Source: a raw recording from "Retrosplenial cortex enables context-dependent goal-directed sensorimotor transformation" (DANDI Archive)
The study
Thirsty head-fixed mice learn to lick for water within 1 s of a 3 ms deflection of one whisker, but only while one of two background noises plays (alternating every 20 trials); licking after a 10 ms tone is always rewarded. The authors ask how context changes the flow of cortical activity from sensation to movement.

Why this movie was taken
One of many widefield sessions in calcium-indicator or control mice; not chosen for its content. Awake mouse PB186 (female, P71, C57BL/6; exact line inferred), jRGECO1a: brighter means more neuronal population calcium. Left dorsal cortex through the skull, no single cells; anterior right, lateral up, midline along the bottom; top right corner outside the brain. Brown noise throughout (whisker rewarded). Whisker deflections at 2.9 s (first lick ~3.3 s, water), 11.8 s (~12.1 s, water) and 18.2 s (no lick response); no-stimulus trial at 28.8 s (no lick response). Other movements unlisted. Approximate atlas positions (x from left, y from top, %): whisker S1 (36,42), whisker S2 (34,26), auditory (26,18), tongue/jaw S1 (61,41), tongue/jaw M1 (74,52), anterolateral motor (80,66), whisker M1/M2 (70,81), retrosplenial (43,90). 200 frames, 0.15 s each (15 raw averaged), 0-29.85 s; 27.8 µm pixels, enlarged 2x. dF/F minus each pixel's 25th percentile, -4.9% (black) to +8.2% (white); no haemodynamic, motion or bleaching correction, so blood volume and movement also alter brightness.

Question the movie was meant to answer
Does cortical brightness change around whisker deflections, licks and the no-stimulus trial, and if so where and when?

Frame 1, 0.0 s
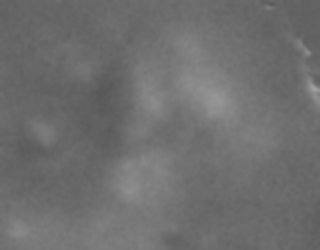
The left dorsal cortex of an awake, thirsty mouse is being read out through jRGECO1a, whose brightness follows pooled calcium in thousands of neurons and their processes per patch, not single cells. In mice, a whisker deflection normally reaches contralateral whisker S1 through brainstem and thalamus, and S2 within tens of milliseconds. Activity can then spread to whisker motor cortex and, if the mouse licks, to tongue/jaw and anterolateral motor areas. Brown noise marks the context in which that deflection earns water, so the experiment probes how context gates this route from touch to licking. At 0.15 s per frame, the earliest steps will largely merge.

About 3 s before the first deflection, the cortex is at rest with respect to the task but not silent. Weak, patchy signal sits at and just anterior to tongue/jaw S1, between it and whisker S1, medial to whisker S1, and in posterior cortex that is probably visual. Whisker S1 and adjoining S2 lie in a relatively dim band, leaving room for an evoked rise. The patches probably reflect spontaneous activity or small orofacial and limb movements, though uncorrected blood volume could contribute. One frame cannot separate these.

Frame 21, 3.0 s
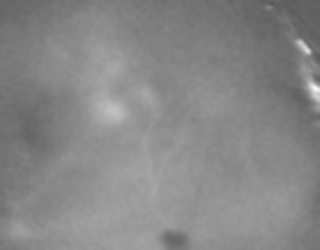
The deflection has reached whisker cortex. Within about 0.1-0.25 s of the 2.9 s stimulus and before the first lick (~3.3 s), whisker S1 carries the strongest focal signal, with weaker foci in or near S2 and in somatosensory cortex just anterior to whisker S1. None of this focus was present at 2.5 s, so a volley relayed through thalamus is the likely source. This frame cannot give the order of S1 and S2.

Medial and frontal cortex, including whisker motor cortex, also brightens broadly. That could be spread toward motor areas, arousal or lick preparation, but vessel outlines and the bone edge sharpen too, so movement probably adds to it.

Before the stimulus, posterior, probably visual cortex dimmed deeply near 1.1 s and partly recovered by 2 s, when an arc of activity formed from anterior S1 toward frontal cortex, then faded. Both changes are spontaneous with respect to the task; the dimming could be a neuronal lull or increased blood absorption.

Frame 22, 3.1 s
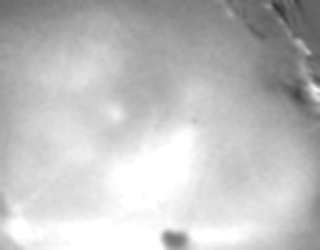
The response has grown from a local touch signal into near-hemisphere-wide activation, at roughly the moment of the first lick (~3.3 s). The strongest rise is not in whisker S1. Cortex medial and anteromedial to it, probably limb and trunk sensorimotor cortex, climbs to the top of the scale, as does a midline strip including retrosplenial cortex and reaching medial frontal areas. The mouse is probably moving its body as it starts to lick, and arousal may add to this.

Whisker S1 keeps a small focus, now less prominent against its surroundings, while the focus just anterior to it no longer stands out. A broad lateral patch spans S2 and auditory cortex. Whisker motor and anterolateral motor cortex brighten, but tongue/jaw M1 stays comparatively modest, so no selective lick-motor focus is visible.

Blood volume usually changes too slowly for this jump, and brain movement, evident at the anterolateral bone edge, poorly explains such smooth patches, so much of it is probably calcium.

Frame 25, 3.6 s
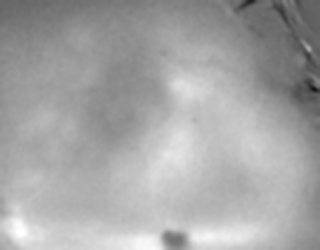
The cortex is shifting from the near-hemisphere-wide surge to a pattern more consistent with licking, but areas leave the surge at different speeds. Whisker S1 falls fastest: its focus is weak by 3.3 s, its signal is roughly half by 3.5 s, and it now sits in a dim band, as expected after a 3 ms touch. Tongue/jaw S1 hardly falls, so a compact focus at its posterolateral edge, faint at 3.1-3.3 s, stands out by 3.6 s mainly because its surroundings have dropped. A weaker band runs from it past tongue/jaw M1 toward anterolateral motor cortex. Tongue and jaw feedback, water contact and ongoing lick commands probably all contribute, and 0.15 s frames cannot separate them.

Limb and trunk cortex stays at the top of the scale through 3.3 s, then declines gradually and at about 6% is still among the brightest areas, together with the midline strip. Retrosplenial and medial frontal cortex also decline but remain well raised. The medial drive therefore outlasts the touch response, probably because body movement and arousal continue through licking, although displacement, decay of the calcium signal and growing blood absorption could all shape the fall.

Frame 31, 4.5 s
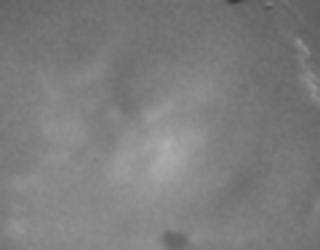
The broad, lick-related activation is winding down, but in separate local bursts rather than one smooth decay. A compact focus at auditory cortex, extending weakly toward S2, brightens by 3.8 s, peaks near 3.9 s and fades by 4.1 s. It could reflect sounds of licking or water delivery, but no sound is listed at that moment. The tongue/jaw S1 focus holds until about 3.9 s, then weakens and is nearly gone by 4.5 s, as expected if tongue and jaw feedback lessens, although lick times are not given.

Limb and trunk cortex surges again at 4.1-4.2 s, without the midline or frontal cortex rising with it, then drops quickly to a faint residue. This local pattern suggests a limb or trunk movement, perhaps a posture change. The bone-edge pattern changes abruptly at 4.2 s, after this rise began, so displacement alone explains it poorly. Retrosplenial and medial frontal cortex decline more gradually; waning arousal, slower calcium decay and increasing blood absorption could all contribute.

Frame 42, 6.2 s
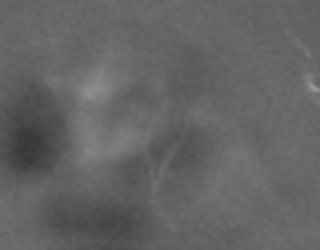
Cortex has left the lick-related state and returned to spontaneous, patchy activity that shifts between areas within a few hundred milliseconds. The broad activation is largely gone by 4.8 s. With no listed stimulus, a focus then appears in somatosensory cortex just anterior to whisker S1 by 5.1 s, peaks near 5.6 s and is gone by 5.8 s, when a smaller one sits at the medial edge of whisker S1. By 6.2 s activity lies posterior to whisker S1, near S2, with a weaker arc medially. Self-generated whisking or face movement could drive this sequence, but so could internally generated activity.

Limb and trunk cortex dims, and posterior, probably visual, cortex and a patch near retrosplenial cortex fall sharply between 5.8 and 6.2 s. That speed favours a neuronal lull over slow blood changes, and makes a lull likelier for the similar 1.1 s dimming. A forked vessel, brighter than its surroundings from about 5.4 s, suggests that vascular changes or slight displacement also contribute.

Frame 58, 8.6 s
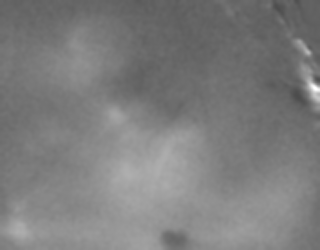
Without any listed stimulus, the cortex moves from a posterior lull through shifting sensory bursts to a broad medial activation. Probable visual cortex does not simply stay silent: it is deeply dim at 6.3 s, slightly active at about 6.5 s, dim again at 6.6 s, and brighter than most of the field by 6.9-7.2 s. The patch near retrosplenial cortex is darkest at 6.6 s. Such fast reversals further favour neuronal lulls and rebounds over blood absorption. Two lulls 0.3 s apart lie at the limit of this sampling, but visual and retrosplenial cortex share spontaneous bouts of about 5 Hz in awake mice (PMC12894671), so an undersampled rhythm is possible.

Whisker S1 holds a focus at 6.6-6.9 s, as compact and as strong against its surroundings as after the 2.9 s deflection, so this site also activates without a listed touch, perhaps through self-generated whisking. Activity spreads around tongue/jaw S1 and somatosensory cortex medial to it from about 7.0 s. By 7.8 s it reaches the area just anterior to whisker S1 and weakly extends frontally, then fades by 8.1 s. Spontaneous face, jaw or forelimb movement could explain this.

By 8.6 s limb and trunk cortex and the midline strip rise together, with an auditory focus and a compact whisker S1 focus. This partly resembles 3.1 s, suggesting that much of that surge was movement or arousal rather than touch. The sharp bone edge shows brain displacement, which may add to it.

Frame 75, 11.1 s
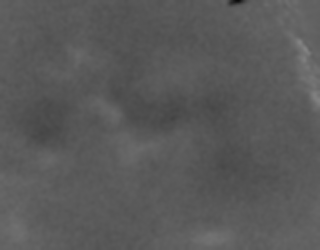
The cortex passes through a second spontaneous cycle of local sensory bursts and broad medial activation, then falls quiet about 0.7 s before the next deflection. The 8.6 s surge is largely gone by 9.0 s, leaving a weak limb-cortex patch. Somatosensory cortex anterior to whisker S1 activates at 9.4 s. By 9.9 s foci appear at the border between whisker S1 and S2 and in and behind auditory cortex, where they strengthen by 10.2 s. With no listed sound, this auditory activity weakens the case that the 3.9 s focus was a response to lick or water sounds.

By 10.7 s limb and trunk cortex, the midline strip and medial frontal cortex rise together, closely repeating 8.6 s, and the same small spot in whisker S1 lights up with them. The bone edge sharpens both times, so a body movement with arousal and perhaps whisking probably drives the pattern, though brain displacement may inflate it.

By 11.1 s nearly all areas are dim, including probable lateral visual cortex and the band anterior to whisker S1; whisker S1 itself keeps only a faint remnant of its focus. Reduced neuronal drive is likely, with increased blood absorption possibly adding to it.

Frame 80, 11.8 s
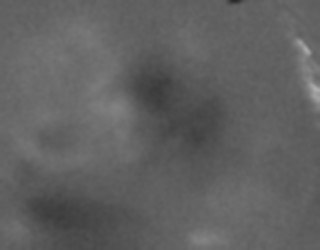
The second deflection reaches a cortex that is already busy, and whisker S1 has so far answered only modestly. Just after the 11.8 s stimulus and before the first lick (~12.1 s), a focus appears in whisker S1 that was absent at 11.7 s, with broader lateral brightening over S2 and auditory cortex. Place and timing fit a thalamic touch volley, but the focus is weaker than at 3.0 s and no stronger than spontaneous ones. This frame starts closer to its stimulus than the 3.0 s frame did, so an indicator still rising could explain part of the difference. Whisker motor cortex brightens too faintly to show spread.

Before the touch, a spontaneous focus just anterior to whisker S1 appears at 11.3 s and shifts medially by 11.4 s, while frontal cortex brightens weakly. By 11.6-11.7 s the focus's site has turned dim, probably a lull after the burst, so touch did not start it. By 11.8 s dimming also includes tongue/jaw S1, and posteromedial cortex, probably visual and retrosplenial, drops abruptly. This speed favours reduced neuronal activity over blood, although the sharpened bone edge means brain displacement may contribute.

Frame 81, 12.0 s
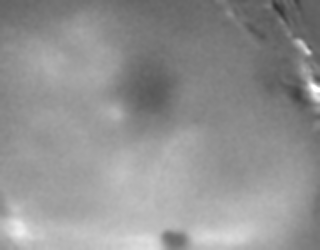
The second trial moves from a first touch response to broad medial activation, just before or around the first lick (~12.1 s), as at 3.0-3.1 s. Whisker S1 strengthens too: its compact focus roughly doubles and now stands out from its surroundings as clearly as in the first trial, while auditory cortex and neighbouring lateral areas brighten broadly. About 0.2-0.3 s after the deflection this fits a touch volley still building in the indicator, but the same spot also lit up during the untouched surges at 8.6 and 10.7 s, so movement or whisking may contribute.

Within about 0.15 s, retrosplenial cortex and the midline strip reverse from deep dimming to strong signal, and limb/trunk cortex, whisker motor cortex and medial frontal cortex rise with them. Body movement and arousal accompanying lick initiation probably drive much of this, since 8.6 and 10.7 s looked similar without a listed touch. Touch-driven spread or lick preparation cannot be excluded.

Cortex just anterior to whisker S1 remains relatively dim, perhaps still recovering from its earlier burst. Tongue/jaw S1 has climbed out of its dimming, but neither it nor tongue/jaw M1 forms a lick-selective focus. The sharp bone edge and the returning dark midline spot indicate displacement, which may inflate the midline rise.

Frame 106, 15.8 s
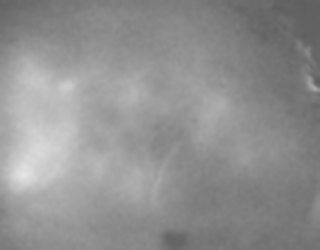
The cortex peaks in the second lick-related surge, then leaves it through repeated limb/trunk bursts and shifts to a posterior state. Limb and trunk, retrosplenial and midline cortex are highest near 12.1 s, around the first lick. The midline strip then fades steadily, while limb and trunk cortex surges again at 12.8-12.9 s, weakens by 13.2 s and stays strong from about 13.6 to 14.4 s with little midline or frontal rise, as at 4.1-4.2 s. Limb or posture movements therefore probably drive these bursts.

Tongue/jaw S1 again forms a focus at its posterolateral edge, from about 12.3 to 12.8 s. It lies at the first-trial site and has about three-quarters of that focus's contrast, so tongue and jaw feedback during licking is a good explanation, although it is shorter-lived and lick times are not given.

Whisker S1 sits in a dim band by 12.6 s, consistent with a brief touch response. From about 13.9 to 14.6 s it and its medial edge hold a focus, with another behind S2, and no listed deflection, perhaps from self-generated whisking.

Between 15.2 and 15.8 s a large posterior territory, probably visual cortex, activates strongly, with a weaker band from tongue/jaw S1 toward its motor area. No visual stimulus is listed, so eye movement, an arousal change or internally generated activity could explain it. A sharpening vessel suggests minor vascular or motion effects.

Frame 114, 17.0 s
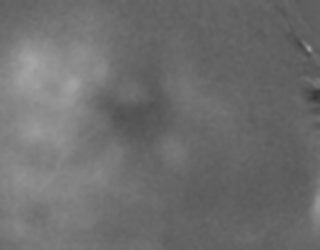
The spontaneous posterior activation shifts laterally, then wanes, leaving all but the lateral posterior cortex quiet about 1.2 s before the next deflection. By 15.9 s the broad activity in probable visual cortex gives way to two compact foci behind auditory cortex and whisker S1. They stay strong until about 16.4 s as the posteromedial focus fades. Their position suggests lateral higher visual areas, perhaps driven by eye movement or internally generated activity. At 17.0 s this lateral territory has lost about half its signal but is still the brightest part of the field.

Posteromedial cortex, including retrosplenial, stays moderately raised until 16.5 s, and a small limb-cortex focus appears at 16.4 s, then weakens. Frontal and tongue/jaw areas are already dim by 16.4 s, so less movement or arousal drive is plausible.

Whisker S1 and its medial and anterior borders dim progressively to 17.0 s, probably through reduced neuronal activity, although blood absorption could contribute at this slower pace. Between 16.5 and 16.8 s the bone edge changes and the midline dark spot vanishes together, so displacement probably explains that spot better than vascular change and may exaggerate the final drop.

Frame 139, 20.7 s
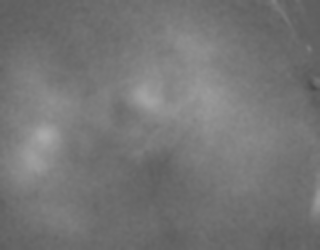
The third deflection (18.2 s) evokes a small, local response in whisker cortex but no lick-related surge. Between 17.4 and 17.6 s a spontaneous focus sits between whisker S1 and its anterior neighbour; by 17.9-18.0 s a strong one stands in posteromedial limb or trunk cortex. At 18.1 s whisker S1 is dim. At 18.3-18.4 s, about 0.1-0.4 s after the stimulus, a compact focus appears at the same whisker S1 spot that lit up after the other two deflections. It stands out about two-thirds as clearly as those and is nearly gone by 18.6 s. Place and timing fit a touch volley through thalamus, although this spot also activates spontaneously.

Activity then passes to the area anterior to whisker S1 (18.4 s) and on toward tongue/jaw S1 (18.6 s). From about 18.8 to 19.4 s whisker S1 is active again with a band through tongue/jaw M1 to anterolateral motor cortex. Frontal licking areas can thus brighten without a lick response, perhaps through orofacial movement or a withheld plan. Limb and midline cortex stay low, unlike the licked trials, which fits the idea that their surge belonged to movement or arousal.

Activity then moves to retrosplenial cortex (19.5 s, when sharp vessels and the midline spot suggest displacement), to probable forelimb cortex (20.1 s), and to the area anterior to whisker S1 and probable visual cortex (20.7 s), resembling spontaneous cycling.

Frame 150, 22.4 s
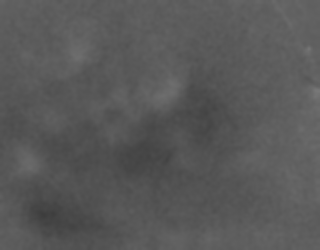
With no listed stimulus, the cortex activates its mouth-related route, then falls into a lull. Somatosensory cortex anterior to whisker S1 weakens by 21.0 s and flares again at 21.3 s, when a second focus forms at the anterior edge of tongue/jaw S1. This one persists to 21.6 s, with a band through tongue/jaw M1 toward anterolateral motor cortex. Spontaneous orofacial movement probably drives it, which weakens the withheld-plan reading of the 18.9 s band.

Recently active sites then go dim: visual cortex by 21.6 s, and by 21.8 s the area anterior to whisker S1, deeply, with an arc into the mouth-motor band. This burst-then-lull order and speed favour withdrawn excitation or recruited inhibition over blood, although the bone edge and midline spot change too, so displacement may add to the overall dimming.

By 22.4 s weak activity returns anterior to whisker S1, while tongue/jaw S1, limb/trunk and posteromedial cortex stay low. Auditory cortex brightens weakly at 21.8 s and again now, probably spontaneously.

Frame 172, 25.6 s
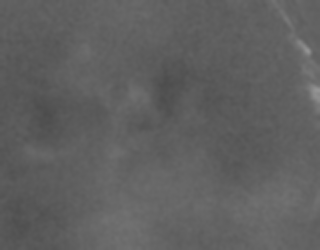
With no listed stimulus, the cortex recovers from its lull and cycles through another run of local bursts. A compact burst anteromedial to whisker S1 flares at 22.5-22.7 s and is gone by 22.8 s. By 22.9 s auditory cortex brightens while whisker S1 dims. By 23.4 s activity anterior to whisker S1 returns and reaches its medial edge. By 24.0 s it has shrunk to a small focus with dim surroundings, while foci appear in probable visual cortex, near the medial border of tongue/jaw S1 and, more weakly, in anterolateral motor cortex.

By 24.6 s limb cortex and somatosensory cortex medial to whisker S1 are active, while the site anterior to whisker S1 and the frontal licking areas are dim. This again fits burst then lull, with limb or posture movement a plausible drive. The bone edge shifts too, so displacement may deepen the wide dimming. The limb focus is gone by 25.1 s. Activity anterior to whisker S1 returns and, with whisker S1 and mouth areas, is moderately raised at 25.2-25.4 s.

By 25.6 s most of these areas have fallen again. Only retrosplenial and adjoining medial cortex edges up, by less than half a percent, so no medial surge is present; the sharpening bone edge suggests slight movement at most.

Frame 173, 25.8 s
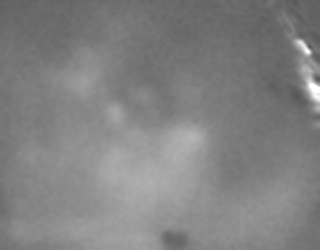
With no listed stimulus, the cortex launches another broad medial activation within about 0.15 s, out of a nearly quiet state. Limb and trunk cortex climbs most, strongest at its anterolateral corner, probably forelimb cortex, while the midline strip, retrosplenial and medial frontal cortex rise more moderately. A compact focus appears in whisker S1, at the spot that also lit up after the deflections and in the 8.6 and 10.7 s surges, with a patch behind S2. Tongue/jaw M1 and the area anterior to whisker S1 rise less.

This is the third such surge without a touch, after 8.6 and 10.7 s, so the similar surges around licking at 3.1 and 12.0 s cannot be read as touch signals alone. A body movement with arousal, perhaps with whisking, is the likely drive. The bone edge and returning midline spot show brain displacement, which supports movement but may inflate the overall brightening; the separate cortical foci are harder to explain that way.

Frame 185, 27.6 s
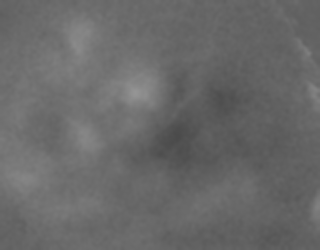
The medial surge peaks in limb cortex, then gives way to sensory bursts about 1.2 s before the no-stimulus trial. Within one frame of the surge's start, near 25.9-26.0 s, probable visual cortex joins it and the whisker S1 focus becomes as distinct as after the first deflection, although nothing listed touched the whisker. Self-generated whisking during a body movement could explain it. By 26.1 s limb and trunk cortex is strongly active, hottest in its posteromedial part; by 26.4 s the peak lies in probable forelimb cortex while retrosplenial and medial frontal activity wanes. This shift suggests changing limb or posture movement outlasting a broader arousal signal. Limb activity collapses by 27.0 s, and the midline spot disappears, consistent with movement ending.

The area anterior to whisker S1, dim during the surge, forms a focus by 27.3 s that broadens by 27.6 s. Weaker foci then lie near auditory cortex, posteromedial to whisker S1 and in probable visual cortex, resembling earlier spontaneous cycling.

Forelimb cortex is now dim, as is a patch anterior to tongue/jaw S1. The abrupt forelimb drop after 27.3 s fits a neuronal lull, but about 1.2 s after peak activity, activity-driven blood inflow usually builds in cortex and could also absorb light. Fine vessels crossing the limb area keep that possibility open.

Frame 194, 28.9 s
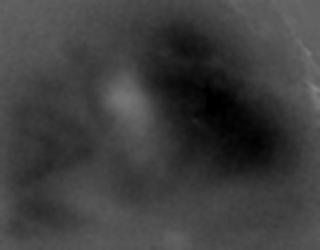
Just as the no-stimulus trial begins (28.8 s), the mouth-related route drops into a lull that was already under way. A dim arc from tongue/jaw S1 to tongue/jaw M1 and anterolateral motor cortex is visible by 28.2 s, clearer by 28.5 s, and near the bottom of the scale by 28.9 s. Its earlier onset rules out a trial-evoked cause. Little activity preceded it there, so burst-then-lull fits poorly; withdrawn drive or active inhibition is more plausible. In a delayed-licking task, tongue/jaw cortex is briefly suppressed after the whisker cue, which helps mice withhold early licks (PMC8285666), but no whisker was deflected here, so the parallel is loose. Blood absorption alone seems too slow, though displacement, hinted at by the midline spot, may deepen the wider dimming.

Probable visual cortex surges between 27.9 and 28.2 s, then turns dim by 28.9 s. The focus anterior to whisker S1 flares at 28.5 s, then activity shifts posteriorly into whisker S1. With no deflection, this shows that a whisker S1 focus near trial onset can be spontaneous, a warning for the modest 11.8 s response.

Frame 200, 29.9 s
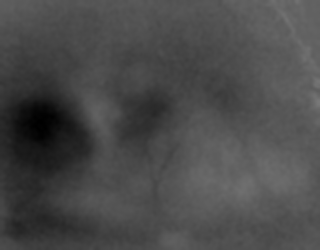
With no deflection and no lick response, the no-stimulus trial contains no broad medial activation like those at 3.1 and 12.0 s. Instead, the cortex passes through the deepest lull seen. At 29.1 s the lull's centre lies just anterior to whisker S1, while tongue/jaw motor cortex partly recovers. Within 0.15 s it becomes far wider: about half of the field falls by more than 3%, including whisker S1 itself, tongue/jaw, limb and anterolateral motor cortex, and probable visual cortex. It persists anteriorly at 29.4 s. That breadth argues against selective lick suppression. A synchronous pause in network firing, as in quiet wakefulness, is more plausible.

Frontal areas release first, near baseline by 29.7 s, while cortex anterior to whisker S1 stays deeply dim until about 29.6 s and probable visual cortex until 29.7 s. The anterior and visual lulls overlap from 29.2 s and both reach the bottom of the scale, so their order does not show a travelling pause; unequal recovery is enough. Posteromedial cortex brightens at 29.4 s, then turns clearly dim, fitting burst then lull.

Onset and release seem too fast for blood, and the bone edge is nearly steady, though a bright midline spot and darkened vessels leave room for some displacement or blood change. By 29.9 s the posterior lull is shrinking, while limb and whisker motor cortex recover toward baseline.

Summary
In this mouse, a whisker deflection normally sends a volley through brainstem and thalamus to contralateral whisker S1 and S2; activity can then recruit motor cortex, and licking adds tongue/jaw feedback. jRGECO1a shows that sequence most clearly in the first trial: a whisker S1 focus at 3.0 s, near-hemisphere-wide activation at 3.1 s, strongest in limb/trunk and midline cortex and declining over about 1 s, then a tongue/jaw S1 focus clearest at 3.6-3.9 s. The second trial repeats it more weakly: a whisker S1 focus that starts at 11.8 s and is as distinct as the first by 12.0 s, a medial surge peaking near 12.1 s, and a tongue/jaw S1 focus at 12.3-12.8 s. The third, unlicked deflection (18.2 s) is followed by a small focus at the same whisker S1 spot (18.3-18.4 s) and later a mouth-motor band (18.8-19.4 s), but no medial surge.

Between trials the cortex cycles through local sensory bursts, lulls and medial surges (8.6, 10.7 and 25.8 s) that probably accompany movement and arousal. It ends in a deep lull that covers about half of the field at 29.2 s and lasts longest in probable visual cortex.

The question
Yes, with limits. Whisker S1 brightens within about 0.1-0.3 s of all three deflections, at one spot, before the lick in the two licked trials and without a lick in the third. Broad medial activation, including limb, retrosplenial and midline cortex, appears only in the licked trials, at 3.1 and 12.0-12.1 s, and tongue/jaw S1 stands out afterwards in both. The no-stimulus trial shows no such surge, only a lull that began before it and deepened (28.2-29.7 s). However, equally distinct whisker S1 foci occur without a listed deflection (6.6-6.8, 8.7 and 25.9 s), as do medial surges, so no single response is beyond coincidence. A calcium-insensitive control recording from another mouse shows diffuse drifts, vessels and edge artefacts but no comparable compact foci, so the foci are probably calcium, while displacement and blood may still inflate the broad changes. With three deflections, one context and unlisted movements, the movie cannot establish causality, S1-to-S2 order or context gating.

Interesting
1. Medial surges without listed touch resemble those at licking, and they light up the same whisker S1 spot as the deflections. Shared movement, whisking or arousal could dominate "task" activity; in a related delayed-licking task, much widespread activity tracked anticipatory movements (PMC8285666). I am fairly confident of the resemblance, moderately of the cause. Regressing activity on video-tracked limbs, whiskers, face and pupil would test this.

2. Local bursts are often followed by lulls. The area anterior to whisker S1 is active at 11.3 s, dim by 11.6-11.7 s and still relatively dim at 12.0 s. Recruited inhibition or withdrawn excitation could reduce later responses. Confidence is moderate for the sequence, low for the consequence. Triggering deflections during bursts or lulls while recording interneurons would test it.

3. Probable visual cortex falls silent repeatedly (0.9-1.7, 6.2-6.6 and 28.9-29.9 s). At 6.3-6.6 s it goes dim, recovers and goes dim again within 0.3 s, which could be an undersampled rhythm like the spontaneous 5 Hz bouts of visual and retrosplenial cortex in awake mice (PMC12894671). Confidence is moderate for the lulls, low for the rhythm: a forked vessel is brighter at 6.2 s and darker at 29.9 s, so vascular change or displacement contributes. The unaveraged frames, with haemodynamic imaging, would decide.

